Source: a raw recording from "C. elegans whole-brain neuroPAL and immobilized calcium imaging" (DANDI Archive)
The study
The dandiset holds NeuroPAL whole-brain structural images, some with unstimulated calcium recordings, with about 30-50% of neuron centers named per dataset. It belongs to a multi-lab collection used to ask how neuron positions vary between animals and whether neurons can be identified automatically.

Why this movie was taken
It is one of many such recordings, not chosen for a particular outcome. A young adult C. elegans (strain OH16230) is immobilized in a microfluidic chip, nose toward the left; no stimulus is logged. The grey panel shows GCaMP in neuronal nuclei: each spot is a nucleus, brighter when its calcium is higher. NeuroPAL colours were imaged separately and are not shown. Spinning-disk confocal; each frame is a maximum projection of 12 planes 3 µm apart, so nuclei at different depths can overlap. About one volume per second, 200 frames, 0-191.3 s; 0.321 µm pixels (field about 160 x 77 µm). This is an excerpt (raw volumes 661-860 of 1500), selected using the authors' activity traces, cropped, binned and smoothed, with fixed contrast and gamma 0.7. No motion or bleaching correction; the head can shift. The view may be rotated or mirrored. Named at mid-clip (% from left, % from top): OLLR (25, 52), OLQDR (28, 57), URYDR (25, 57).

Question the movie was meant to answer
Without a stimulus, does the brightness of individual head nuclei change over time, in which nuclei and when, and are any changes related between nuclei or explained by movement?

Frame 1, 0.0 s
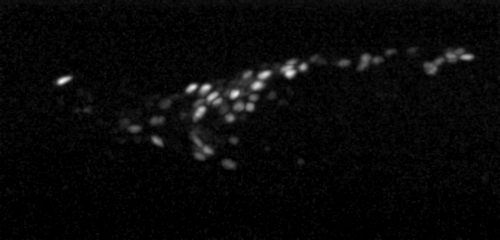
The head nervous system of a young adult *C. elegans* is a set of ganglia around the pharynx, whose neurons send processes into the nerve ring. Sensory neurons pass signals to interneurons, which drive motor neurons of the head and ventral cord. Most of these cells use graded potentials, and depolarization admits calcium through voltage-gated channels. Nuclear GCaMP reports that calcium smoothed over seconds, so it shows sustained activity better than brief events. In other immobilized worms, command interneurons and motor neurons switch together between forward-like and reverse-like states without a stimulus; whether this worm's neurons do so is the question here.

The sparse anterior group, containing the named OLLR, OLQDR and URYDR, lies ahead of the dense ganglia. The nerve ring probably fills the nucleus-poor space between them, since it contains processes rather than cell bodies. OLQDR lies below OLLR in the mid-clip positions, so dorsal is probably down; the string of nuclei trailing backward along the upper edge would then be the retrovesicular ganglion and ventral cord.

At this moment, one isolated nucleus near the nose and several in the dense ganglia are bright, while many neighbours are dim. This is only a baseline: reporter expression and focal depth also differ between cells, so only changes over time can reveal activity.

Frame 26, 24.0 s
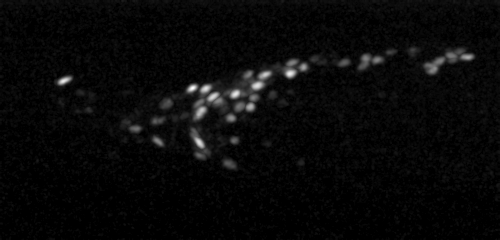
Two neighbouring neurons just behind the presumed nerve ring, on the presumed dorsal side, change in opposite directions without a stimulus. The slender nucleus is dim until about 8 s, then its calcium climbs to a bright plateau by about 16 s that still holds at 24 s. The rounder nucleus beside it fades from about 8 to 15 s and stays dim. Surrounding nuclei keep their positions and most keep their brightness, so whole-head movement or refocusing is an unlikely cause.

Farther back, one nucleus in the tight group leading into the ventral cord fades over the same seconds, from about 8 to 13 s, nearly in step with the rounder dorsal cell some 30 µm away. Two cells so far apart are more easily linked by shared drive than by a local shift. Two cord neurons behind them then brighten, by about 18 and 20 s.

Most of the dense ganglia hold their level, so this looks like activity in a small circuit rather than a whole-network switch, perhaps opposing head or neck motor neurons. That is only a guess from one transition, with none of these cells named. The bright nucleus near the nose changes little, so its brightness alone does not show changing activity.

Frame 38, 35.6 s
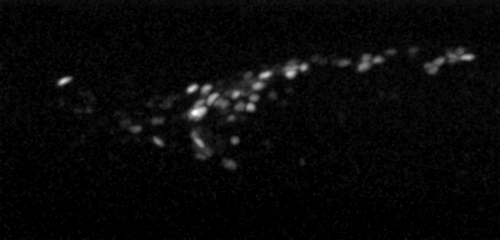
The earlier calcium pattern is giving way to a new one: a broad set of active neurons quiets down and, within a few seconds, others switch on. From about 32 to 33 s calcium begins to fall in at least six neurons of the dense ganglia, from the front through the middle to the rear. A middle one loses about a third by 35.6 s, and a smaller one below it about half. The slender neuron behind the presumed nerve ring, on a plateau until about 31 s, drops with them without returning fully to its dim state.

Between 33.6 and 35.6 s, a neuron at the front edge of these ganglia brightens abruptly, overlapping its neighbour, while one in the presumed retrovesicular ganglion and one in the ventral cord begin a slower rise. Sustained inward current probably ends in one set as depolarization begins in another. This is what a switch of network state would look like, though shared timing does not prove connection.

Most nuclei hold position, so bulk movement cannot explain the opposite changes. The faint anterior nuclei do alter their pattern at 35.6 s, however, so a slight tissue shift could contribute there.

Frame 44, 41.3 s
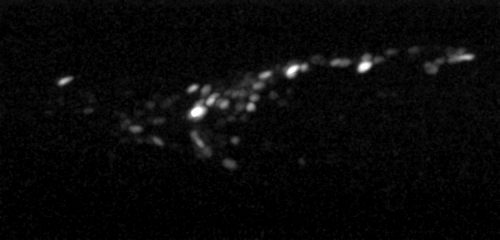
Three widely separated neurons now climb together into a sustained high-calcium state: the one at the front edge of the dense ganglia, one in the presumed retrovesicular ganglion and one farther back in the ventral cord. The front neuron leads and is fully bright by about 36 s, while the other two, rising since about 35 s, are half up by 37 s. Two more cells just behind the front one also gain calcium, and another cord neuron is starting to. All three stay bright at 41.3 s, so this is prolonged depolarization rather than a brief event.

Meanwhile the previously active set keeps losing calcium through the whole of the dense ganglia, its middle neuron falling to about a quarter of its level, and the cord neuron just behind the newly active one dims. Such opposite changes between neighbours, with the nuclei staying in place, argue against movement or refocusing.

The pattern strengthens the case for a network switch. In other immobilized worms, reverse- and forward-active neurons are anticorrelated and carry ventral cord motor neurons with them [PMC7014571], and AVA contacts A-type motor neurons through electrical and chemical synapses [PMC5780044]. The front neuron could be AVA: in two other recordings of this dataset the neuron named AVAL sits at a similar place and holds similarly bright plateaus. Without its name or recorded behaviour, that remains a guess.

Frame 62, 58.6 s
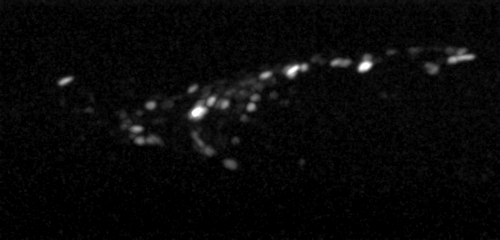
The worm's neurons are holding the new network state: the three cells that rose together, at the front of the dense ganglia, in the presumed retrovesicular ganglion and in the cord, stay bright for the whole 17 s. A cord neuron just ahead of the cord member joins by about 43 s. A plateau this long needs continued depolarization, probably from persistent inward current or recurrent excitation.

Within that plateau, three anterior neurons join more slowly. A presumed ventral cell in front of the nerve ring, a dorsal one and the brighter cell just above it gain calcium between about 42 and 52 s, then stay raised. The dorsal cell lies closest to the position given for OLQDR, though nearby nuclei are crowded. Command-related activity could reach these cells, or residual head-muscle contraction could stimulate a mechanosensory neuron such as OLQ.

The earlier active set drains further, including cells near the upper front edge of the dense ganglia and toward their rear, as calcium clears. The anterior nuclei move with the rest of the head to within a fraction of a micrometre, so movement alone is an unlikely cause of their rise.

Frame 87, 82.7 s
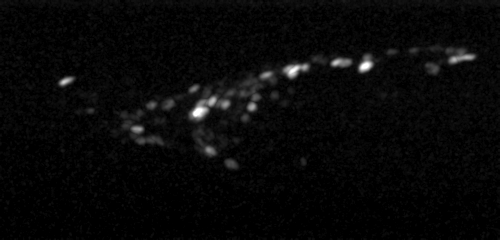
The worm's network stays in the same state: the three neurons that rose together, at the front of the dense ganglia, in the presumed retrovesicular ganglion and in the cord, remain bright to 82.7 s. Their plateau has now lasted more than 40 s, so depolarizing drive must still be renewed. It is not quite even, because the retrovesicular and cord members sag briefly by about a fifth near 68 to 70 s and recover.

A faster rhythm runs within this plateau. The rounder dorsal neuron behind the slender one rises to a peak near 67 s, falls, and rises again by 81 s. A second retrovesicular neuron, some 30 µm away, rises and falls with it, so these are probably calcium signals under shared drive rather than tissue movement. In other immobilized worms, the head motor neuron SMDV oscillates in synchrony with VB01 [PMC7014571]; this pair could be those cells, but neither is named.

The anterior neurons that joined late behave differently from one another. The presumed ventral one falls by about 70 s, as the rounder neuron peaks, recovers by about 80 s and dips again, so the rhythm may reach it with opposite sign. The dorsal one, probably OLQDR, declines without recovering, as an adapting sensory input would.

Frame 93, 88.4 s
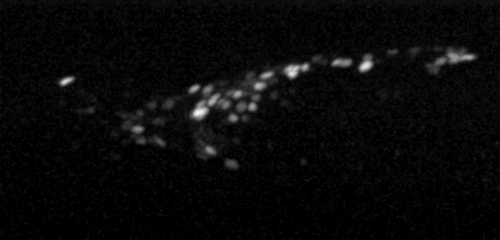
The worm's network is entering another state, and this is the broadest recruitment so far. At least five neurons through the middle and rear of the dense ganglia gain calcium within about 5 s. A lower one emerges first, from about 83.6 s, then others behind and above it from about 84.6 to 85.6 s, and all are still raised at 88.4 s. Neurons at the far rear of the ventral cord brighten from about 84 to 86 s.

All three members of the earlier trio stay lit but have been dimming since about 83 s, the retrovesicular and cord ones by roughly a quarter, so their drive starts to fail as the recruits rise. Two neurons ahead of the nerve ring and one mid-ganglion cell also dim. The rounder dorsal neuron was already raised before the recruits, so it seems to follow its own cycle.

The nose neuron brightens modestly over the same seconds, so it may share some of this drive. The ganglion nuclei hold position and neighbours change in opposite directions, making refocusing an unlikely explanation. In other worms, turn- or forward-related neurons rise as reverse-like activity ends; this could be such a handover, but without identities that is a guess.

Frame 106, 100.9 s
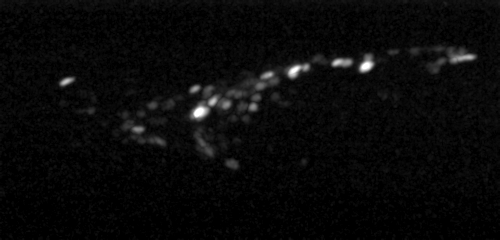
The worm's network reverts to its earlier state: the broad recruitment collapses as the original trio regains calcium. In the dense ganglia, the lower recruited neuron fades from about 92 s and is nearly dim by 97 s, while those behind and above it fall through 97 to 101 s. Part of the far-rear cord group dims too. The front trio member is clearly brighter by 94.2 s, and the retrovesicular and cord members by about 97 s, repeating the front-first order of their original rise.

The competing set was therefore active for only about 10 s, and the handover I suggested at 88.4 s was a brief interruption, during which the cord member lost about 40% of its signal but never fell to its resting level. Mutual inhibition between two neuron groups could produce this alternation, with renewed drive to the trio suppressing its rivals. In other worms, short forward-like bouts can separate reverse-like states, but neither is identified here.

The rounder neuron beside the slender one fades by about 94 s, and its distant retrovesicular partner fades with it. Since both were raised before the recruitment, they probably end a cycle of their own rather than belong to the recruited set. Nearby nuclei stay in place, so refocusing cannot easily explain the opposite changes.

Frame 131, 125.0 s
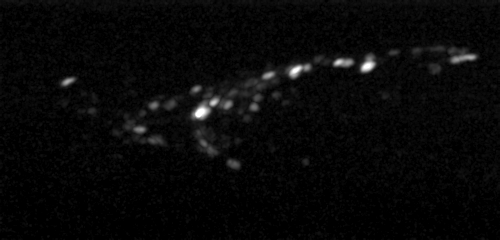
The worm's network has settled back into the trio's state: the front, retrovesicular and cord members stay bright for all 24 s, with no second interruption. The state can therefore resume and last, which fits drive that renews itself, probably through persistent current or recurrent excitation.

Around this plateau, the competing activity keeps draining away. Several mid- and rear-ganglion neurons that were still faintly raised at 100.9 s dim gradually, as do a cell beside the upper front edge and part of the far-rear cord group. Calcium clearance and slow reporter decay could account for some of this tail.

A presumed ventral neuron ahead of the nerve ring rises by about 108 s and stays raised, probably the one that joined late during the first plateau. Its repeated lag suggests slow, indirect input from the command-like state. Its neighbour dims, then returns by 125 s; with the slight tissue shift and the slender neuron's changing outline, movement could explain that part.

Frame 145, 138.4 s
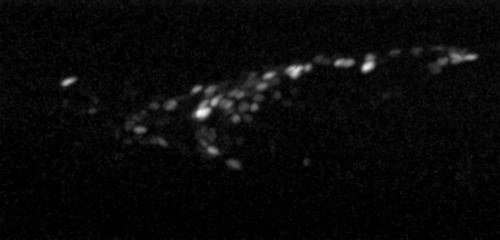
The worm's network is starting a second broad recruitment, much like the one at 88.4 s. In the dense ganglia, the lower neuron again emerges early, by 136.5 s along with a dim cell above it. By 138.4 s both are brighter, and others behind and above them and part of the far-rear cord group have joined. A similar set returning in a similar order suggests a recurring ensemble with shared input or mutual excitation.

Smaller changes come first. The rounder dorsal neuron climbs from about 130 s as the slender one dims, and a cell touching the front trio member brightens by about 132 s. The same retrovesicular neuron that rose and fell with the rounder cell before climbs with it again, which supports shared neural drive over local movement.

The trio remains lit, but all three members are dimming, the retrovesicular and cord ones by about a quarter since 130 s. Part of this loss precedes the recruits, so the old state may be weakening as inhibition from the rival set builds. Ahead of the nerve ring, one presumed ventral neuron fades as its neighbour holds. Ganglion nuclei stay in place, making refocusing unlikely.

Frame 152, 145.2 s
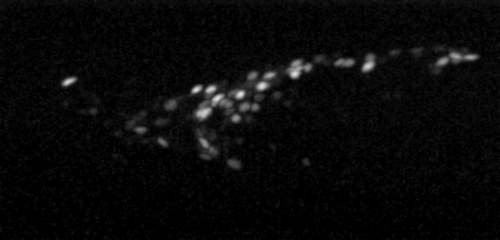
The second recruitment spreads and strengthens as the worm's network leaves the trio's state. A mid-ganglion neuron and one farther back brighten first, clearly by about 140 s. Cells at the upper front edge and above the rear of the ganglia follow by about 142 s. A neuron bordering the retrovesicular trio member emerges by 143 to 145 s, and part of the far-rear cord group also rises. The lower neuron that led the set has only levelled off, so later-joining cells now carry the strongest signal, as expected if excitation spreads through a coupled group.

The whole trio fades together: by 145.2 s the front, retrovesicular and cord members have each lost roughly half of their plateau signal. A steady neighbour overlapping the front member keeps that spot well lit, and another does so in the retrovesicular group. The parallel loss probably reflects growing inhibition or failing common drive, with slow calcium clearance hiding a faster electrical change.

On the dorsal side behind the nerve ring, the rounder neuron dims as the slender one brightens, and the rounder cell's retrovesicular partner falls with it, so another turn of their faster cycle is likelier than movement. The ganglion nuclei hold position, making movement an unlikely cause of the recruitment.

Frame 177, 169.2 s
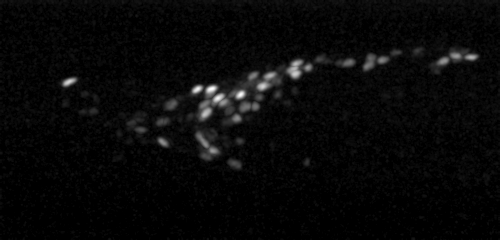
The worm's network completes the handover that failed earlier. The recruited ensemble now holds for over 20 s, where its first bout lasted about 10 s. Neurons at the upper front edge, in the middle and toward the rear of the dense ganglia stay bright.

The trio switches off as a unit: its front, retrovesicular and cord members decline in parallel and are close to their resting level by 169.2 s. What still shines at the front edge and in the retrovesicular group is their steady or newly recruited neighbours. The neuron just behind the cord member emerges from about 153 s, some 10 s after the trio reached half, and stays raised, reversing their exchange near 41 s. In other immobilized worms, forward- and reverse-active neurons are anticorrelated and ventral cord motor neurons follow that state [PMC7014571]. Opposite A- and B-type motor commands could explain the exchange here, but neither cell is named.

Dorsally, the slender neuron holds a plateau until about 160 s and then fades, and its rounder neighbour rises from about 162 to 169 s together with its retrovesicular partner. The ensemble does not change at this moment, so the pair follows a separate rhythm, as head motor neurons do in other worms. The posterior nuclei stay in place.

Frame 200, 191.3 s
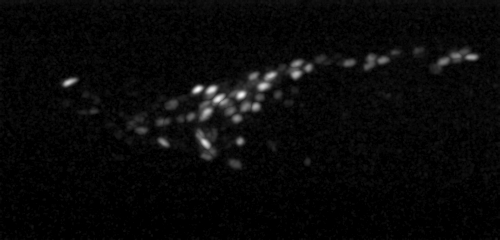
The worm's network keeps the recruited state to the end of the recording: the neurons at the upper front edge and in the middle of the dense ganglia stay bright, now about 50 s after this recruitment began. The trio stays at its resting level.

Within this state, the dorsal pair switches again. The rounder neuron fades from about 174 s, and calcium in the slender one jumps between 177 and 181 s, then holds. One cell in the tight retrovesicular group, which had risen with the rounder neuron, fades alongside it by about 182 s, so it belongs to the same rhythm. Their repeated exchange without an ensemble switch fits opposing head motor neurons: in other immobilized worms, SMDV and VB01 oscillate together and against SMDD [PMC7014571]. The rounder cell and its partner could be SMDV and VB01, but the slender cell's identity is open. The bright body fills only the rear part of the slender outline, so two overlapping nuclei may be involved.

Two small cells ahead of the ganglia rise from about 177 s, and a dorsal cell behind the pair climbs from about 184 s, possibly recruited by the switch. Most nuclei stay in place, so movement alone cannot explain this unstimulated, coordinated activity.

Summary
The worm's head and ventral cord neurons form a network that can hold and exchange activity states without a stimulus, probably through persistent current, mutual excitation and inhibition. At 0 s, neurons at the upper front edge and middle of the dense ganglia have high calcium. Between about 32 and 41 s this whole set falls and gives way to a trio at the front of the ganglia, in the presumed retrovesicular ganglion and in the cord, joined by several weaker cells. The trio stays raised for most of the next 100 s. The competing ensemble breaks in at about 84 s but collapses by 101 s as the trio regains calcium. It returns from about 136 s, and this time it persists: all three trio members fall in parallel, reach half by about 145 s and are near rest by 170 s. By 191.3 s the pattern broadly resembles that at 0 s, so the network has probably returned to its starting state. A dorsal pair behind the nerve ring exchanges activity on a faster, separate schedule, and a retrovesicular neuron follows one member of it closely.

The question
The movie answers most of this. Nuclear calcium clearly changes without a stimulus: the trio is bright at 41.3 s, the competing ensemble rises at 88.4 and 138.4 s, and by 191.3 s the ensemble dominates while the trio is at rest. Changes are related, since cells within each group rise and fall together, the two groups are strongly opposed, and the pattern recurs. Slow drift of about 2 µm, shared by the whole head, cannot easily explain opposite changes between neighbours. It also cannot explain the dorsal rhythm, whose cells match a partner some 30 µm away while nearer nuclei stay steady. The few transitions show correlation, not connection. The active cells lack names and behaviour is unrecorded, so forward- or reverse-like labels are guesses. The front trio member's place and plateaus do resemble those of the neuron named AVAL in two other recordings of this dataset.

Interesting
First, the ensemble's first bout failed after about 10 s, while the second lasted over 50 s. In the first, the cord member of the trio lost only about 40% of its signal before recovering; in the second, the trio was already dimming before the recruits appeared and then fell completely. The switch may need sufficient weakening of the trio to become stable. Confidence is moderate for the events and low for the cause. Identify the cells with NeuroPAL, then optogenetically silence the trio during early recruitment.

Second, the rounder dorsal neuron and one retrovesicular neuron follow almost the same time course through the whole recording (correlation 0.93), while the slender neuron tends to do the opposite, including at about 160 to 181 s with no ensemble switch. In other immobilized worms, SMDV oscillates with VB01 and against SMDD [PMC7014571]. Confidence is high that the rhythm is neural and low for the identities. NeuroPAL naming of these cells would test this.

Third, two cells just ahead of the nerve ring follow the ensemble, bright at 0 and 191.3 s, low in the trio's state and briefly raised near 88 s. They could be RME head motor neurons, which group with forward states and oppose AVA in other worms [PMC13661047]; one has the dorsal place of RMED in another recording of this dataset. Confidence is moderate for the coupling and low for identity. Their names, and traces across all 1500 volumes, would test it.

